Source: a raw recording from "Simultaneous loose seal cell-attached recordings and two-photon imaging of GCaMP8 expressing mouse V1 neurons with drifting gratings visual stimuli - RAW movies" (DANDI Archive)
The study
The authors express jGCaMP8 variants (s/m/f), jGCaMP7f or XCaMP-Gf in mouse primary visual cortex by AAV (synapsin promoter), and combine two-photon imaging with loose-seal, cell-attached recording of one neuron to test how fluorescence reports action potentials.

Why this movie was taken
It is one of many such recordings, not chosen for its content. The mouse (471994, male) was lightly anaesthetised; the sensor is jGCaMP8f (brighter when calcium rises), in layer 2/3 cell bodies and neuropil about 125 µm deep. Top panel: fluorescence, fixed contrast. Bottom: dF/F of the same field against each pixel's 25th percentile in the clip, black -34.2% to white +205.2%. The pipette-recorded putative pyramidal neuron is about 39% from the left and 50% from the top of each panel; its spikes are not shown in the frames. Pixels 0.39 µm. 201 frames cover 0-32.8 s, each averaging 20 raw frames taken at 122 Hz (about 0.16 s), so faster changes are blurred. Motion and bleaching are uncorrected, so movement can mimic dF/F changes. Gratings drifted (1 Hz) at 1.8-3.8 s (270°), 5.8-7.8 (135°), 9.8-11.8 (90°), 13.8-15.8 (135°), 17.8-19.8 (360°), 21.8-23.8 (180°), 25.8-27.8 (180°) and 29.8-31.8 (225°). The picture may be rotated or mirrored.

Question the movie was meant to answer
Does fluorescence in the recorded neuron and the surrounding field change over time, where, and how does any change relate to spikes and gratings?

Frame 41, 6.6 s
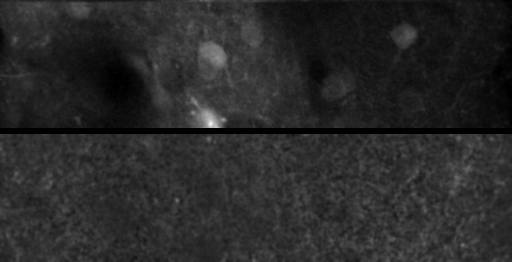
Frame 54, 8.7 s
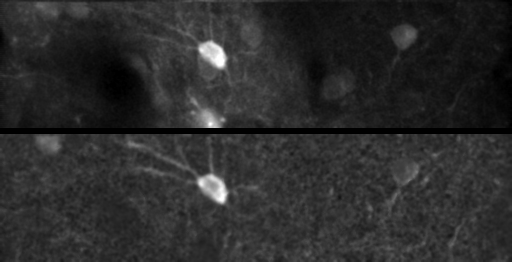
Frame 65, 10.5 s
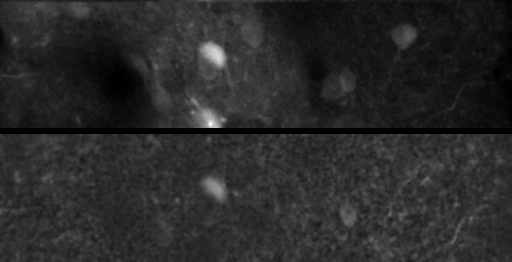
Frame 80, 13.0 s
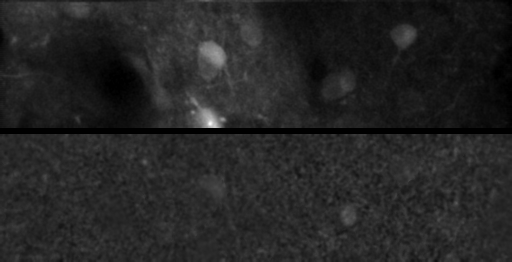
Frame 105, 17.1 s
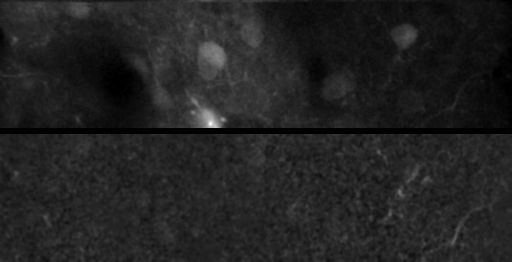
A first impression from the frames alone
Recurring bouton-like puncta that appear mostly during or just after gratings. In the close-ups a small spot near the pair recurs at one position at 6.6, 7.4, 10.5, 11.2, 12.1, 18.7, 19.7, 20.5, 23.3 and 24.3 s. All these samples fall within a grating or 0.7 s or less after one. The spot is not evident at 0-1.8, 4.6-5.6, 13.0-17.7 or 21.2-22.5 s, so it is missing during the second 135 degree and first 270 degree samples. The margin spot above the pair seems to follow it, and the spot below the dark gap is on at 18.7, 19.7 and 24.3 s. Presynaptic boutons or spines can report calcium as isolated puncta, so one or a few visually driven axons could explain the pattern. Small depth shifts bringing fixed puncta into focus are the main alternative. The notes discuss only field-wide neuropil in this period. The contact sheets sample few frames, so the grating link is tentative.

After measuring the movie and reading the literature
Bouton-sized spots light up with visual gratings
In mouse visual cortex, dozens of bouton-sized specks between the cells brighten while a striped pattern drifts across the screen and fade within about a second after it stops, but almost all stayed dark in one repeat of a direction that had driven them eight seconds earlier.

Two tests came out against or could not be run. Pre-trial neuropil brightness does not explain the missing response described below, and the source of the spots cannot be tested, because no axon is marked or traced.

What is seen: between the cell bodies, small spots brighten with certain gratings. The first reader's main spot and its upper-margin companion respond in 4 of 6 usable gratings (135, 90, 360 and 180 degrees) and not in the other two (270, and 135 again). Each is about 2 um across, rises within 0.5-1.1 s, climbs until the grating ends and half-falls 0.6-1.3 s later. The lower-margin spot is different, clear in 1 of 6.

Artefacts do not fit well. Before 24.2 s the field shifts by at most 0.3 px; movement and image components explain under 10% of either trace. The upper spot follows neither the edge cell nor wrap-around, and neither spot follows the recorded neuron's spikes. A tiny axial shift locked to the stimulus remains possible. Averaging 20 raw frames blurs timing but cannot make such responses.

The spots belong to a wider set: 43 of 388 candidates are locked to the grating period, against under 2% at neighbouring frequencies, and 4 of 5 other movies show this clearly, the same-mouse movie only weakly. Of 65 puncta chosen on two gratings, 45 and 33 responded in two held-out ones. This is ordinary visually evoked activity in small compartments. Boutons are likely by size, but spines or cross-cut dendrites would look alike.

The loose end is the second 135-degree grating. Of 47 puncta selected without using either 135-degree trial, 41 responded to the first and 3 to the second. Fixed tuning cannot do this. A brief low-response state under anaesthesia is a guess: the successful 360-degree trial started from equally low neuropil, and in the five other movies brighter pre-trial neuropil went with smaller, not larger, responses. An unseen stimulus, adaptation or slight defocus also remain. It is one trial in one movie; no other movie repeats it.

The source paper reports strong neuropil signals but analyses cell bodies in the passages read. Single-bouton visual responses in V1 under similar anaesthesia (PMC8918919) and grating-driven neuropil (PMC5519560) are published. I therefore score the puncta as known biology, clearly visible in reused data, with one unexplained shared failure.

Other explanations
1. Depth shift bringing fixed puncta into focus: ~4%. For: no depth correction; large motion after 24.7 s. Against: shift <=0.3 px before 24.2 s, trial-to-trial structural correlation 0.96-0.98, motion/image terms <10%. A stimulus-locked axial shift too small to alter larger structures cannot be excluded.
2. Light leak or field-wide brightening: ~1%. Against: annulus subtraction; 2 of 6 full-contrast gratings gave nothing; contrast correction.
3. Scan wrap-around for B: ~1%. Against: rank r 0.12 with edge cell, 0.83 with A.
4. Bright active cell: ~3% for A (rank r 0.09). B lies on a dendrite of that cell at 8.4-9 s, so part of B is dendritic then.
5. For the missing trial: display fault or stimulus unseen ~20%; adaptation ~15%, weakened by responses 4 and 8 s later; undetected focus change ~10% (its structural correlations, 0.959-0.977, are slightly the lowest); other ~15%.

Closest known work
Nearest, passages opened: PMC8918919, responses of single LPN boutons in V1 to visual orientation stimuli under 0.2% isoflurane plus chlorprothixene, with ring-shaped background subtraction. Same scale and similar anaesthesia; differs in labelled thalamic axons, unknown identity here.
PMC5519560 (passages opened): grating-evoked neuropil signals in V1 L2/3, more reliable than nearby somata, noise correlations coherent over at least 200 um and stronger under light anaesthesia. Differs in patches rather than puncta, OGB/GCaMP6s.
PMC5974322 (passages opened): thalamocortical bouton imaging; cites direction-selective L1 boutons.
PMC4338011 and PMC9722264 (search openings only): anaesthesia and state effects.
What is left as new: only the near-complete, shared one-trial failure at punctum scale, seen once; I did not find it in print in a limited search.

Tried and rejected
Not runnable: 122 Hz traces, axial position, field potential, eye or screen record, axon marker. Came out against me: pre-trial neuropil level does not predict the failure; A-B coupling is weak in quiet periods; 814 is weak.
Rejected: edge-cell wrap-around; one axon for all named spots, as C and A2 differ; link to recorded spikes, A p 0.78 and B p 0.39 against shifted trains; field-brightness contrast scaling, though it cuts held-out responses in 825 and 834 by about a fifth to a third.
PC1 was not used as a focus measure, being grating-locked itself. Puncta picked on the mean of all trials are circular and were replaced by split-trial selection. The claim in my first draft that all 65 were larger in the first 135 trial is dropped as evidence, because they were selected on it.
Averaging: 20 raw frames per frame (0.16 s) blurs fast events and affects the rise times, but cannot create 2-s responses in register with gratings. The bottom panel's percentile baseline was avoided by using the top panel. The excerpt holds 6 usable gratings and only one repeated direction, so it limits the failure claim.

